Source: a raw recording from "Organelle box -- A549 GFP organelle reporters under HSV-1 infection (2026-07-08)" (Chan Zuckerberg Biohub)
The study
Live A549 human lung adenocarcinoma cells, each well carrying one GFP-tagged organelle marker, were left uninfected or infected with mCherry-tagged herpes simplex virus 1 at MOI 3 and imaged on an Andor Dragonfly spinning-disk confocal. The collection allows organelles to be compared with and without infection.

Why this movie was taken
It is one of 18 uninfected control fields (wells A4, D4) for this marker, against 32 infected fields (wells B4, C4). It was not chosen for what it shows. Four panels of one field: top left, GFP-PEX3 (peroxisomes), the archive's maximum projection, which may not span the cells' full depth; top right, label-free phase reconstructed from brightfield, one plane; bottom left, viral mCherry channel, one plane (no virus was added here); bottom right, Hoechst (DNA), one plane. Seven frames, at 0, 3, 6, 9, 12, 15 and 18 h after virus was added to the infected wells; 0.351 µm per pixel. Fluorescence is reduced in size, with fixed contrast and gamma 0.7; the brightest parts can saturate. Bleaching, drift and focus are uncorrected. Cells can move, divide or detach unseen between frames. Fields of one well may overlap and are not independent replicates.

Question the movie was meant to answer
Without infection, do peroxisome distribution and signal, nuclei, and cell number or shape change over 18 h, and if so how?

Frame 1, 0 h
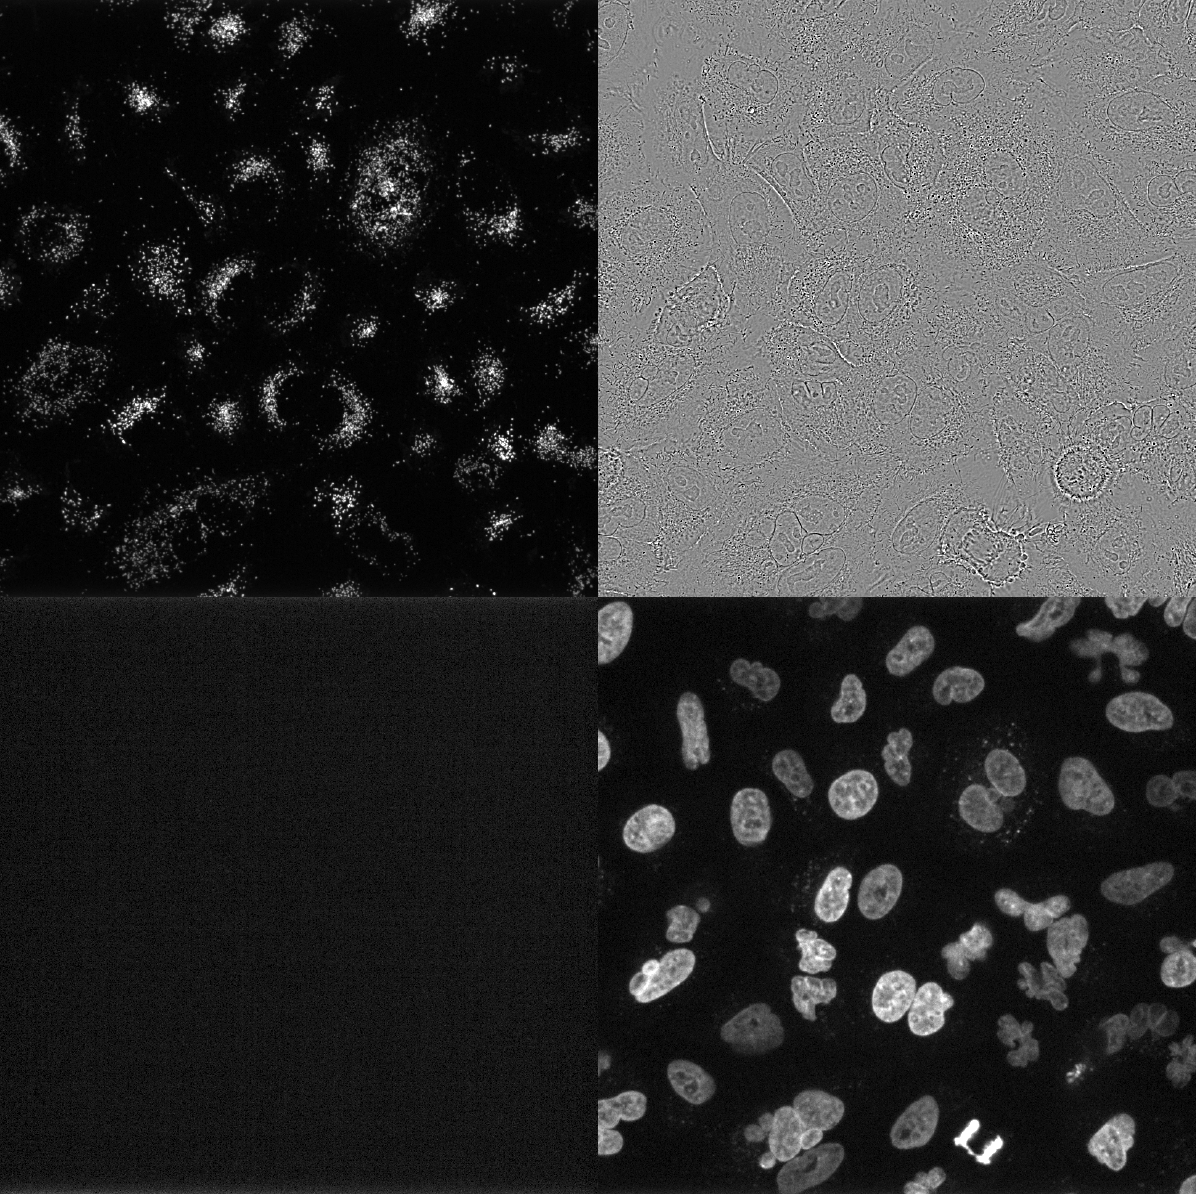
These A549 cells, a lung adenocarcinoma line with alveolar type II-like traits, are growing as an uninfected, spread layer that is still cycling. GFP-PEX3 sits in the peroxisome membrane, where PEX3 normally helps insert other membrane proteins. Peroxisomes oxidise very-long-chain fatty acids, handle hydrogen peroxide and serve as a platform for antiviral MAVS signalling, and in mammalian cells they travel along microtubules. This control asks how they and their host cells change over 18 h without HSV-1, and the mCherry channel accordingly shows only background.

Most cells hold their peroxisomes as separate puncta gathered beside the nucleus, in compact clusters or crescents, probably around the microtubule-organising centre. A few large cells spread them widely, including a bright one with two nuclei. Signal differs between cells, which could reflect tag expression as well as peroxisome number.

Many nuclei are already lobed or accompanied by micronucleus-like bodies, so irregular nuclei here cannot be blamed on virus; past segregation errors are a likely source. One rounded cell is in anaphase, its two condensed chromosome sets apparently still joined by a chromatin strand. Another rounded cell contains only small, bright DNA fragments in this plane, so it may be dying, or dividing out of focus.

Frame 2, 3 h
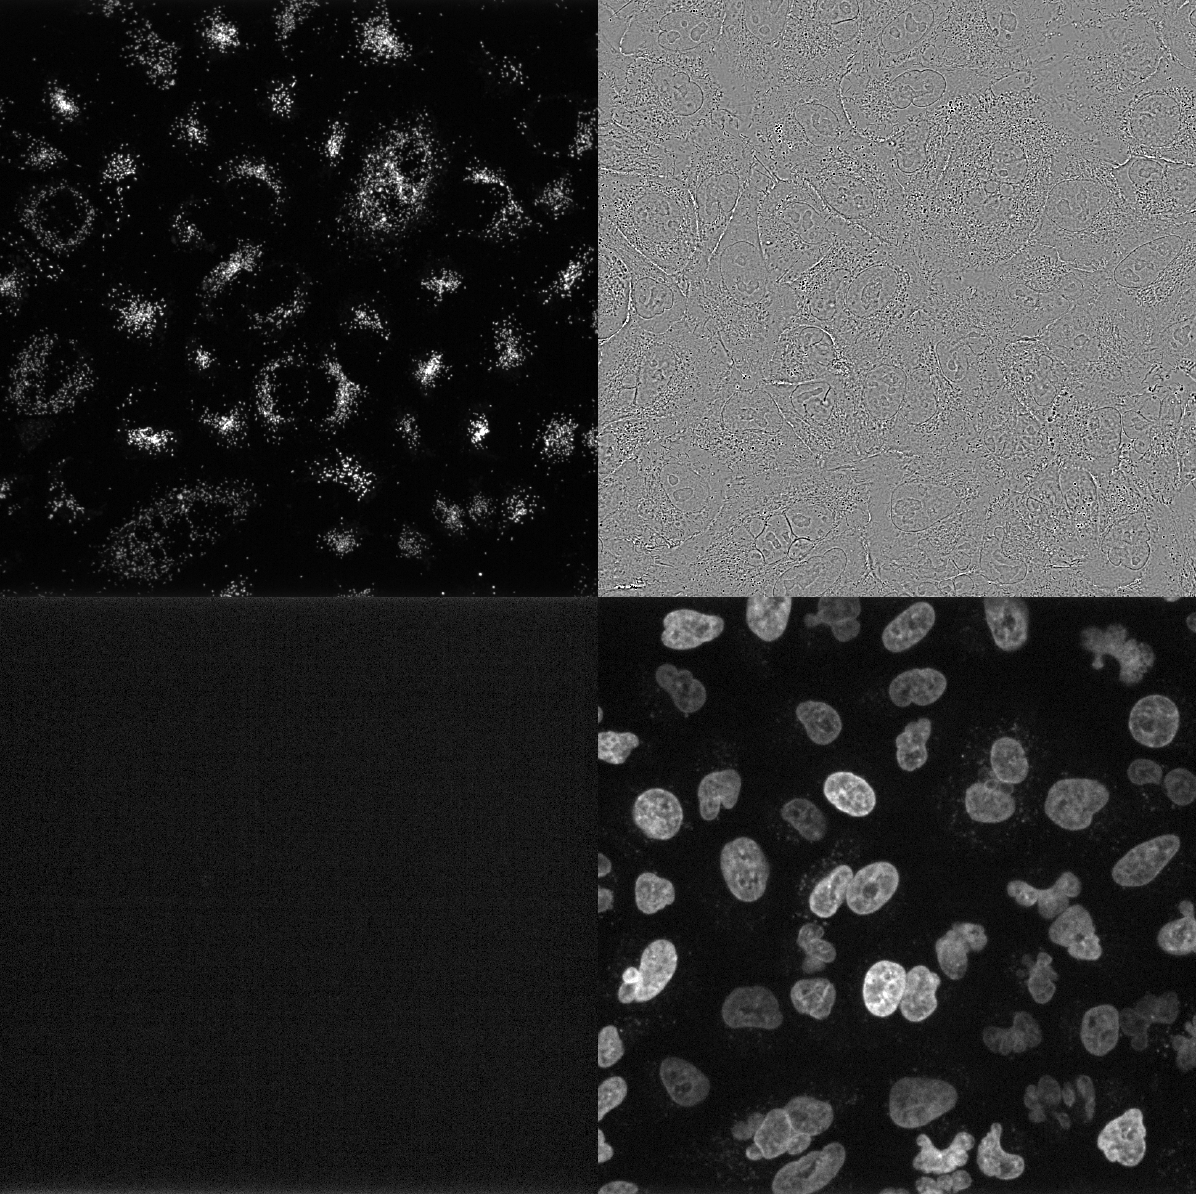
Both rounded cells left mitosis and spread again, so neither bright, refractile outline remains. The anaphase cell has apparently become two neighbours with lobed or bent nuclei, each beside its own compact GFP-PEX3 cluster, where peroxisomes had been scattered. The mother's existing peroxisomes were probably shared out and then regathered near each daughter's microtubule-organising centre. Misshapen daughter nuclei fit the strained chromatin strand seen earlier and show abnormal nuclei forming without virus.

The other rounded cell now looks more likely to have been dividing than dying: a group of small, decondensed nuclear lobes lies near its former position, with two peroxisome clusters alongside. Chromosomes that lag or scatter can be enclosed separately like this, though the division itself was not caught.

Elsewhere, cells shifted position and some peroxisome crescents opened into looser rings around the nucleus, but most clusters stayed perinuclear and the large binucleate cell kept its wide array. Overall PEX3 signal shows no clear change.

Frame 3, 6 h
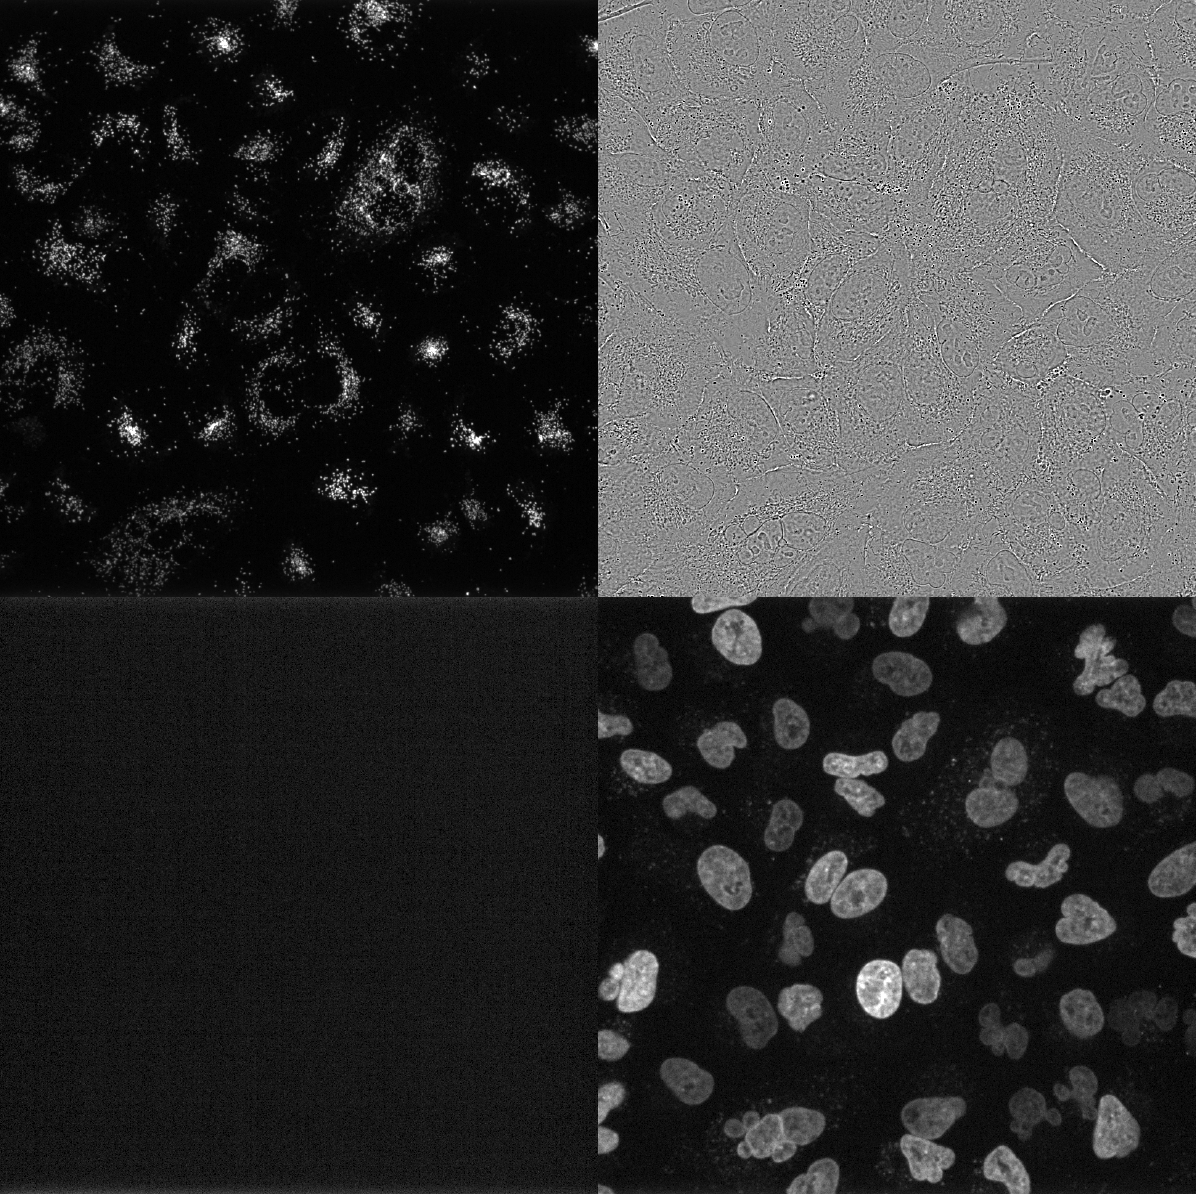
The uninfected layer is still dividing. A bright oval nucleus near the field's centre has been replaced by two smaller, tightly apposed nuclei, with a refractile cell border between them. The mother was probably in G2 at 3 h and passed through mitosis between frames. Its PEX3 crescent has become two looser groups, one per apparent daughter, consistent with inherited peroxisomes not yet fully regathered. Two large round nuclei nearer opposite edges also seem to have given way to smaller pairs, though cell movement makes those lineages less certain.

The cluster of small nuclear lobes has separated into two groups, each with a larger body, satellite micronuclei and its own peroxisome cluster, which strengthens the case that this was a faulty division rather than death. Some other lobed nuclei look rounder, either from post-mitotic expansion or from turning within the single plane.

Several compact peroxisome clusters have loosened into arcs or partial rings while others stay tight, and the binucleate cell keeps its broad array, so the change is local remodelling rather than a shared response. mCherry remains at background.

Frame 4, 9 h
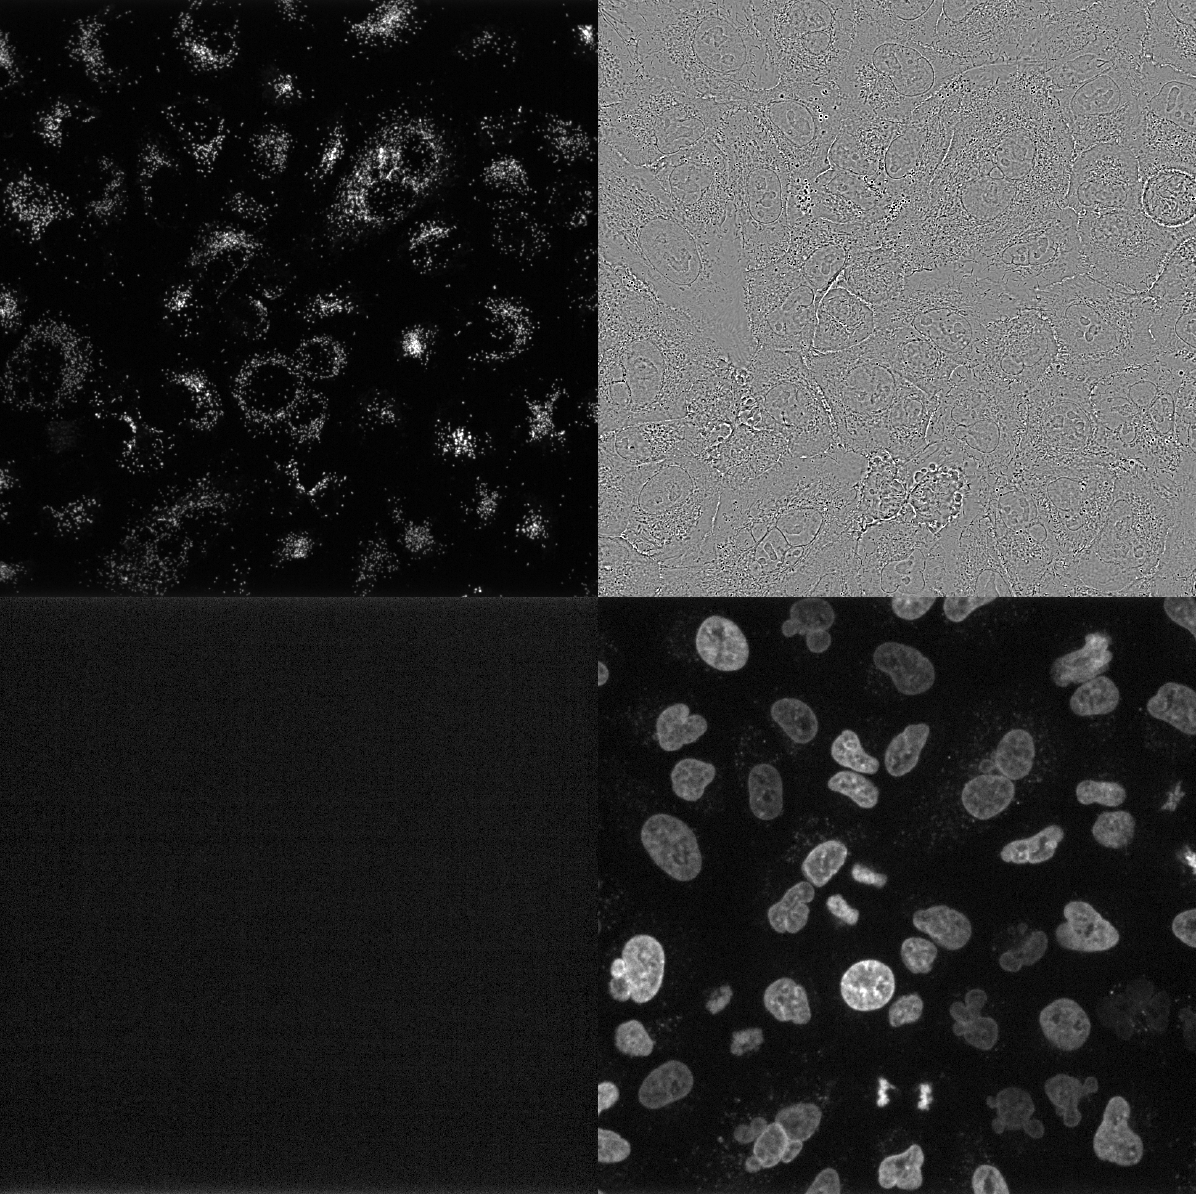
The uninfected layer has the most divisions yet seen. Three cells are caught in late anaphase to telophase, each with two small condensed chromosome sets where one interphase nucleus lay at 6 h. Two of these cells have bubbled outlines, and one is deeply pinched between its daughters; this is probably cortical blebbing during cytokinesis rather than death. A fourth cell, near the field's edge, has rounded up around condensed chromatin, and very bright, compact chromatin in a neighbour cut off by the same edge may be a fifth mitosis. Two other interphase nuclei have given way to smaller pairs.

Dividing cells rearrange their peroxisomes without virus. One telophase cell's compact GFP-PEX3 cluster is now strung out irregularly, while the puncta of the pinched cell partly gather between its chromosome sets. Mitotic microtubule remodelling probably loosens the perinuclear gathering. In one newly divided pair, each nucleus already has a partial ring of peroxisomes.

The brightest nucleus has rounded and its chromatin has become coarser, suggesting prophase. The binucleate cell keeps its broad array, and mCherry stays at background.

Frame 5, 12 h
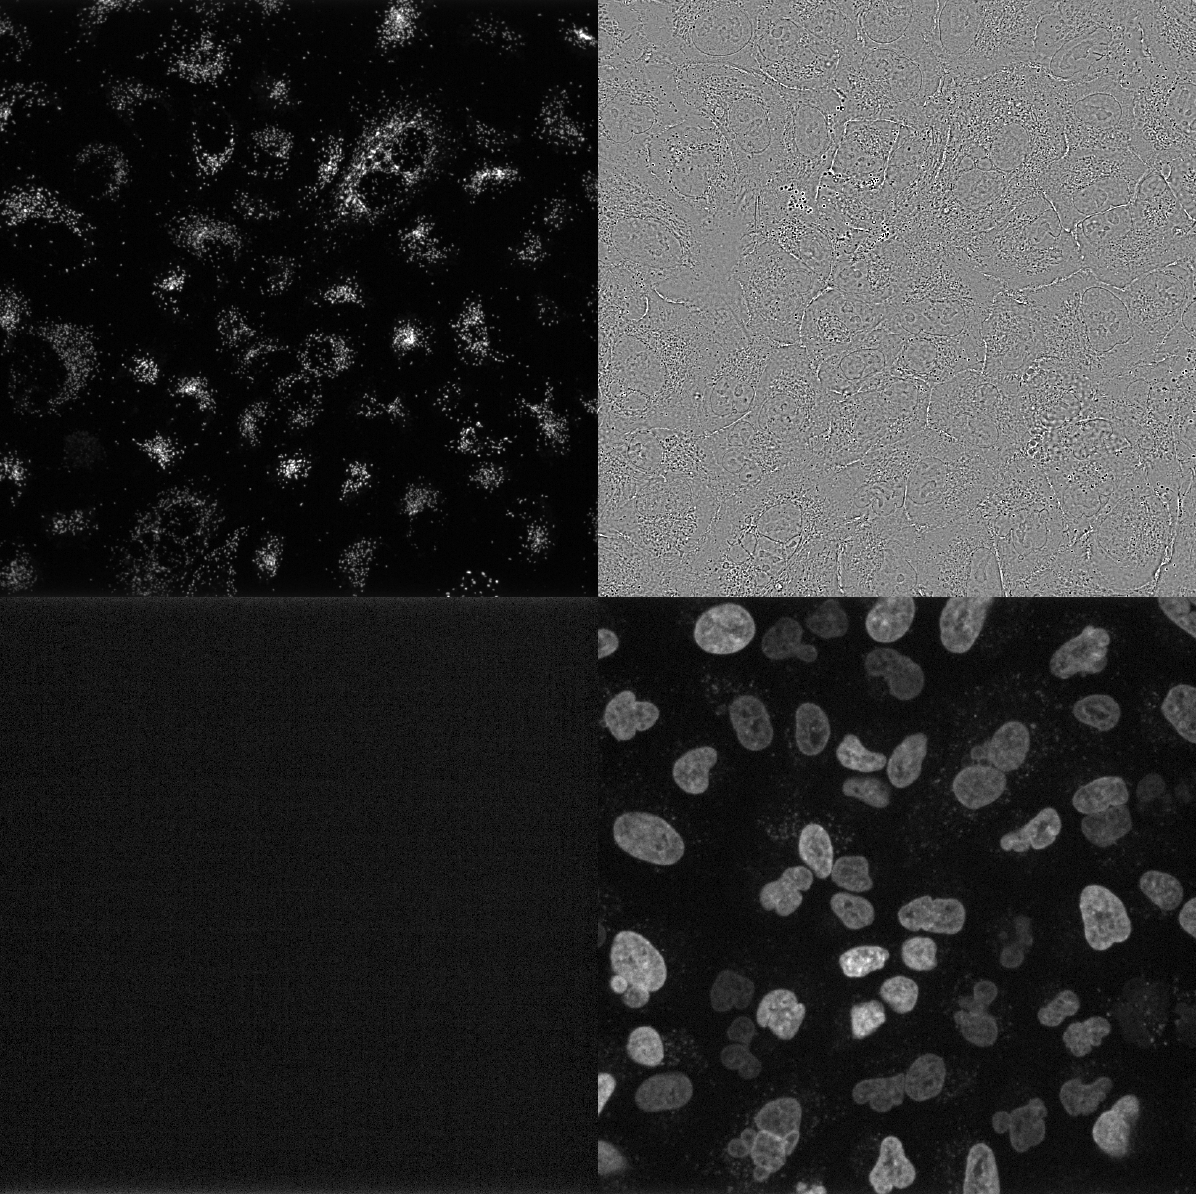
The uninfected cells caught dividing at 9 h have finished and returned to interphase. All three late-anaphase or telophase cells now have paired, decondensed nuclei and have spread again. One pair is smooth, while the other two include lobed nuclei, so nuclear irregularity keeps arising or being inherited without virus. The brightest nucleus has become two small bright ones, supporting the prophase reading. The rounded cell near the edge has apparently also left a pair of dim nuclei.

The daughters have rebuilt their perinuclear peroxisome pools within 3 h. GFP-PEX3 that was strung out in one telophase cell, or partly gathered between chromosome sets in the pinched one, now forms a compact cluster beside each daughter nucleus, probably as interphase microtubules re-formed. A newer division shows the opposite phase: a large round nucleus has given way to two small lobed ones, the cell is still granular and bubbled, and its formerly tight cluster is dispersed.

The binucleate cell keeps its broad array, and mCherry stays at background.

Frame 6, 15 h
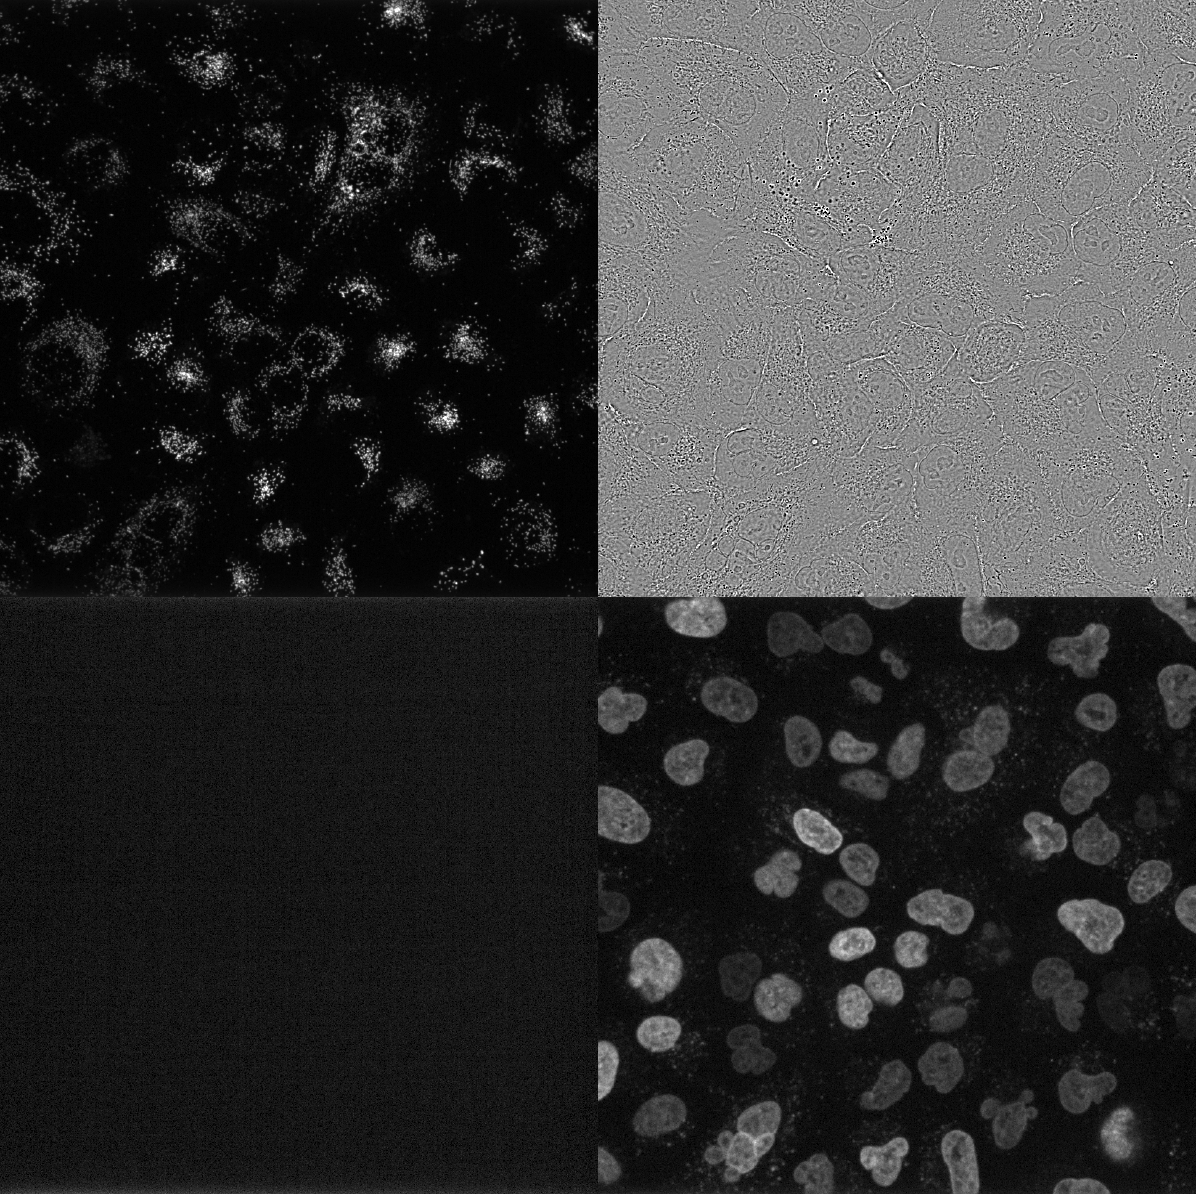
The uninfected layer keeps dividing, though fewer mitoses are caught than at 9 h. Near the top of the field, one bent interphase nucleus has given way to two small, irregular ones, with refractile borders around the new cells. Its compact GFP-PEX3 cluster is now sparse and scattered, as in earlier fresh divisions.

The still-bubbled division of 12 h has moved on, but perhaps not to two separate cells. Its two lobed nuclei are larger and dimmer, more so than the slow Hoechst fading seen in every nucleus, so their chromatin is probably decondensing. They now touch, no cell border shows between them in this plane, and their scattered peroxisomes have regathered within 3 h into one compact cluster beside both. One shared cluster would fit a single organising region in a common cytoplasm, so cytokinesis may have failed. The bright daughter nuclei near the centre have become rounder and smoother.

One bright nucleus near the edge is now blurred while its peroxisomes have spread into a broad disc; it may be entering mitosis, or rising out of focus. Two large interphase cells have opened crescents into rings, and the binucleate cell's array is still broad but less clearly hollowed around its nuclei, so remodelling is not confined to division. mCherry remains at background.

